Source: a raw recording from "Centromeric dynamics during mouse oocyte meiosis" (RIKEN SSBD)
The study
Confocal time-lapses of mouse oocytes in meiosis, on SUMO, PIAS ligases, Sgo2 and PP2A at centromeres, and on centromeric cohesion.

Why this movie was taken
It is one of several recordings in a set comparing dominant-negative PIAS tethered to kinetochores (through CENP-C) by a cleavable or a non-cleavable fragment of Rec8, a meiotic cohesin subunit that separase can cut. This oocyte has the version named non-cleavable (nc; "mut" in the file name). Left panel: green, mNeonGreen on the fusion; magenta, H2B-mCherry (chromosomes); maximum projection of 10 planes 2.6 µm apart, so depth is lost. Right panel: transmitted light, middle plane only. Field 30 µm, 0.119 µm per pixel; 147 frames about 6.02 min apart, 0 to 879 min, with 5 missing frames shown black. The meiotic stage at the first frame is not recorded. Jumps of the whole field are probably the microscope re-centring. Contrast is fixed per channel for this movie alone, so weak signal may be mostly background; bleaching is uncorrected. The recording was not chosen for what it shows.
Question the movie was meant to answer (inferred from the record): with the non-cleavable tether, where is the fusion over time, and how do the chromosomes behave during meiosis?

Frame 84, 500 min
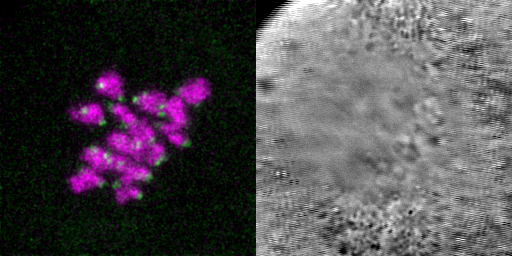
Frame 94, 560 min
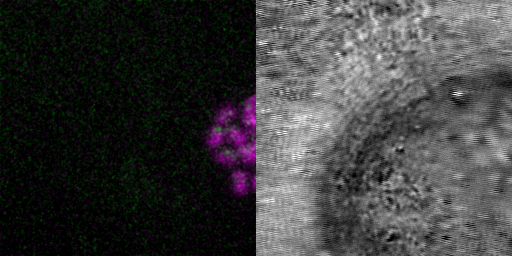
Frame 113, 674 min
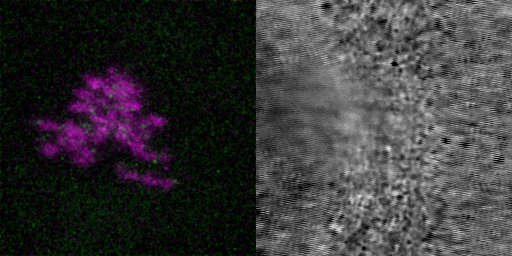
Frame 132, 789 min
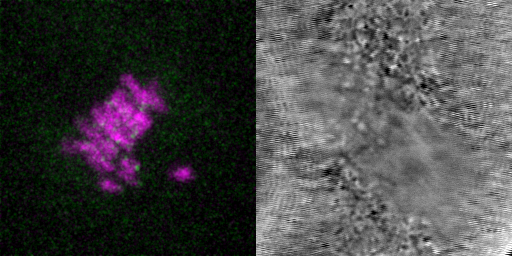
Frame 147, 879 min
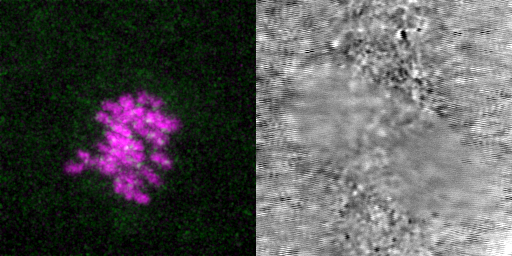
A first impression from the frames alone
Meiosis II chromosomes repeatedly leave and rejoin the plate, and the strays are chromatid-sized. Seen: after the set reopens (about 620-638 min), columns or bands form at 656, 771-789 and 873-879 min, and the first two break up again; short rods leave on both sides for about 4 h. Isolated bodies hold about 2-2.5% of the set's H2B, against about 6% for separable dyads at 548 min (measured in the notes). Known: a chromatid without its sister cannot be held under balanced poleward pull, and Sgo2-PP2A should keep centromeric Rec8 until anaphase II. Inference: centromeric cohesion was lost after homologue separation, perhaps because dominant-negative PIAS stayed at kinetochores past anaphase I. The notes report the same scattering in a second non-cleavable oocyte and more compact plates in cleavable ones, but few oocytes were compared and none lacked the fusion.

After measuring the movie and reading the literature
Half-chromosome-sized pieces scatter in meiosis II
In three of three usable mouse eggs carrying a SUMO-blocking protein on a tether designed not to be cut, most pieces that stray from the chromosomes in the second division are half-chromosome sized, as if sister chromatids had come apart early, but in neither of two eggs with the cuttable tether.

An oocyte in meiosis II should hold its 20 two-chromatid chromosomes (dyads) on one plate until fertilisation. Here, with dominant-negative PIAS on a tether named non-cleavable, the set reopens after telophase I and sheds short rods for about four hours. Detached bodies appear in 36 of 40 usable frames, with a median 2.2% of the set's H2B; a chromatid should hold 2.5% on average and a dyad 5%.

Two needed tests cannot be run: kinetochore counts on the strays, and a control with active ligase or no fusion. A third, whether the fusion stays on one tether and leaves on the other, was uninformative. The cause is therefore untested here.

What is seen is a size difference. Strays are mostly chromatid-sized in three of three usable non-cleavable oocytes (2.2, 2.0, 1.7%) and dyad-sized in two of two cleavable ones (5.3, 6.6%), at three thresholds and also just after reopening. Scattering alone does not separate the groups: cleavable L28 scatters as widely as this oocyte with intact dyads, and non-cleavable L26 has a fairly tight plate. By the letter of the first reader's own test, L28 counts against the idea; stray size answers it.

When cohesion is lost is less clear. The few resolvable bodies at anaphase I are dyad-sized in two non-cleavable oocytes, so pairs were together then. Just after reopening, 4 of 13 and 3 of 12 bodies in L24 and L23 are still dyad-sized or touching, and in L23 one stray of about 3.4% seems to become two of about 1.9%.

Rejoining rests on one body that fits a return between frames 139 and 146 and on a detached share that swings from 0 to 12.6%. Depth is projected and frames are six minutes apart, so a single return could be an overlap. The bands are weak dips, only partly at the stated times. Projection would make strays look larger, so it does not explain their small size.

The best explanation is loss of centromeric cohesion after homologue separation while the SUMO pathway is blocked. That is almost certainly what the movies were made to show: citing papers lead to Ding et al. 2018, and one says that it found PIAS to be needed for cohesin maintenance after anaphase I. I could not open it. The nearest paper I opened, PMC9858517, already shows freed chromatids scattering and about 62% returning. Real, but explained; I score it low for novelty.

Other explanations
1. Strays are small dyads. For: the smallest mouse dyad is about 2.3% of the set (established knowledge). Against: up to five strays at once; 67-88% of body-frames below 3% in three oocytes against 0-2% in two (0-11% over all thresholds). 0.05.
2. Ordinary slow alignment of intact dyads. For: cleavable L28 scatters as widely (narrow-axis SD 2.77 against 2.96 µm) and for long. Against: does not explain half-sized strays. 0.05.
3. Cohesion loss from another cause: failed protection at anaphase I, the non-cleavable Rec8 fragment itself, or oocyte/batch variation. For: no ligase-competent control; 3 against 2 oocytes; L28 is from another session (160628), though L26 is too and L33 shares the main movie's session. Against: dyad-sized anaphase I bodies (few); cited result of the source paper. 0.25.
4. Projection, averaging or segmentation artefact. Maximum projection hides overlap in depth: it under-counts the main group, which makes strays look larger, not smaller, and it can mimic a rejoining. Different compaction biases the fractions, but L24 and L28 have similar spread. Cannot easily make a twofold size difference. Below 0.05 for size; about 0.3 for any single rejoining.

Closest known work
Nearest opened: PMC9858517. Rec8 Trim-Away in mouse metaphase II eggs, H2B live imaging: single chromatids scatter and about 62% of misaligned ones realign within 3 h. Same behaviour; cohesion there is lost acutely in metaphase II, here after meiosis I.
Ding et al. 2018 (no PMC id found, not opened): inferred source, same conclusion on SUMO/PIAS and cohesion; live excursions unchecked.
PMC12436617 (opened): single chromatids after meiosis I when separase escapes cyclin B1 inhibition; cites the SUMO route. Same outcome, different cause.
PMC8629431 (opened): Rec8 cleavage and loss of protection after meiosis I; related mechanism.
PMC9194678 (opened): cites Ding et al. only.
PMC5454377 (abstract only): premature sister separation in meiosis II with age.
Left as new: only the live detail in this perturbation, and that stray size rather than scattering separates the tethers.

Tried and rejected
Plate spread as discriminator: fails (narrow-axis SD: non-cleavable L24 2.96, L23 2.78, L26 1.82; cleavable L28 2.77, L33 1.50 µm). Foci per stray: too weak, none on 47/84 (L24), 79/98 (L23), 33/33 (L26), 72/86 (L28); L33 2/13. Green loss as proof of cleavage: uninformative. Tracking all strays: insecure at 6 min. Anaphase I sizing in L23 and L33: sets unresolved or cut. L3: set left the field.

